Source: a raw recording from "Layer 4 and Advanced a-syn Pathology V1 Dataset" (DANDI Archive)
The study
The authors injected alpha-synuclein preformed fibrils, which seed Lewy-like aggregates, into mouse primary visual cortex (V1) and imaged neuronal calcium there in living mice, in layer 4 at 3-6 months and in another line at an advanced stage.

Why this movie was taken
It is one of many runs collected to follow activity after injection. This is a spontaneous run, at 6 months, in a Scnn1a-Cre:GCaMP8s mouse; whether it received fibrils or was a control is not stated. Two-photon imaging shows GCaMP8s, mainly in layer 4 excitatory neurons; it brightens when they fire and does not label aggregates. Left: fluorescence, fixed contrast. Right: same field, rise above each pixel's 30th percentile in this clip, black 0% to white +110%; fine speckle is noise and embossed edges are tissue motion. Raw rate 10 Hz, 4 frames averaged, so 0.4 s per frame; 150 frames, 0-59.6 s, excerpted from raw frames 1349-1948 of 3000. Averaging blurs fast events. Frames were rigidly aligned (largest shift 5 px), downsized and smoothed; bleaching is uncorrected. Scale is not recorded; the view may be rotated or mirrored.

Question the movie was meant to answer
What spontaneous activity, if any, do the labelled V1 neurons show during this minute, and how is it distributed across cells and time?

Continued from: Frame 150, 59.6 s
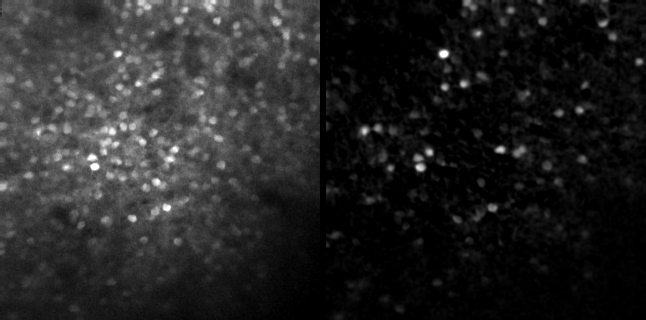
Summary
Layer 4 excitatory neurons receive thalamic input and excite one another, while unlabelled inhibitory cells restrain them. Spiking lets calcium in and brightens GCaMP8s. In this minute somatic activity stayed sparse and passed among changing small sets of cells, while a diffuse signal between them rose and fell across the whole field.

At 0.0 s one neuron below the cluster dominated. By 15.6 s another cell below the cluster was firing in probable bouts, while a far-left neuron stayed raised from about 7.6 to 23 s. Two left-edge neighbours rose one after the other at 27.6-28.4 s. From 37.2 s recruitment broadened to a peak near 44 s, then cells declined at different rates. A right-edge neuron stayed raised from 36 to about 55 s. At 51.6 s a neuron at the cluster's right side brightened with thin processes, and it was strongly active again from 53.6 to about 56 s. By 59.6 s a different set, including a cell well above the cluster, was active.

The diffuse signal fell 15-20% below its usual level at 2.0-2.4, 30.4 and 56.4 s, with smaller dips between. These drops reached every region and came without loss of focus, so shared neuropil activity is the likeliest source. Tissue movement adds doubt mainly around 52-55 s.

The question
Mostly answered. The labelled neurons were spontaneously active: typically about 6% of some 240 visible somata were clearly raised above their surroundings, ranging from about 1% at 30.4 s to 13% near 44 s. Onsets were staggered and no more coincident than expected by chance, and correlations between cell pairs were very weak (about 0.02-0.04), though slightly above chance. By contrast, diffuse patches across the field moved together, and about half as many somata were active during the deep lulls as at other times. So firing was sparse in cells but riding on shared slow fluctuations. In layer 2/3 of mouse V1, neuropil is likewise far more coherent over distance than single cells [PMC5519560].

Some signals were brief (near the upper edge, 15.2-16.8 s), while others lasted many seconds (right edge, 36-55 s). Spike counts and fast synchrony cannot be read at 0.4 s per frame. Treatment is unknown, so no effect of fibrils can be inferred.

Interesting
1. Some neurons stay bright for seconds, and one below the cluster dips and rebounds (9.6-15.6 s). This could mean persistent or bout-like spiking, from behavioural state, recurrent excitation or altered excitability. I am fairly sure the signals are prolonged, but unsure of the cause. Test with spike inference on the 10 Hz data, running and pupil records, and treated versus control mice.

2. The diffuse signal collapses field-wide for one or two seconds (1.6-2.8, 29.6-30.8, 56.0-56.8 s), and fewer somata fire then. Brief population lulls set by arousal or shared input could explain this. I am fairly confident the drops are shared and not caused by focus, less so of their origin, since slow changes in illumination or detection were not independently recorded; quiet somata lost less contrast than a simple gain change would predict. Similar swings occur in three other spontaneous runs, including other mice, so they are not peculiar to this recording. Test with a calcium-independent red label, pupil records and local field potentials. Raised synchrony has been reported in layer 2/3 of somatosensory cortex after striatal fibril injection [PMC8643497], so comparing treated and control mice would be worthwhile.

3. Close neighbours sometimes rise within about a second but end unequally (left edge, 27.6-28.4 and 39.2-41.6 s; right side of the cluster, 54.4-55.2 s). Across the active cells, touching pairs were no more correlated than distant ones, so chance or the shared rises may be enough. Confidence in a local connection is low. Test by stimulating single cells optically.

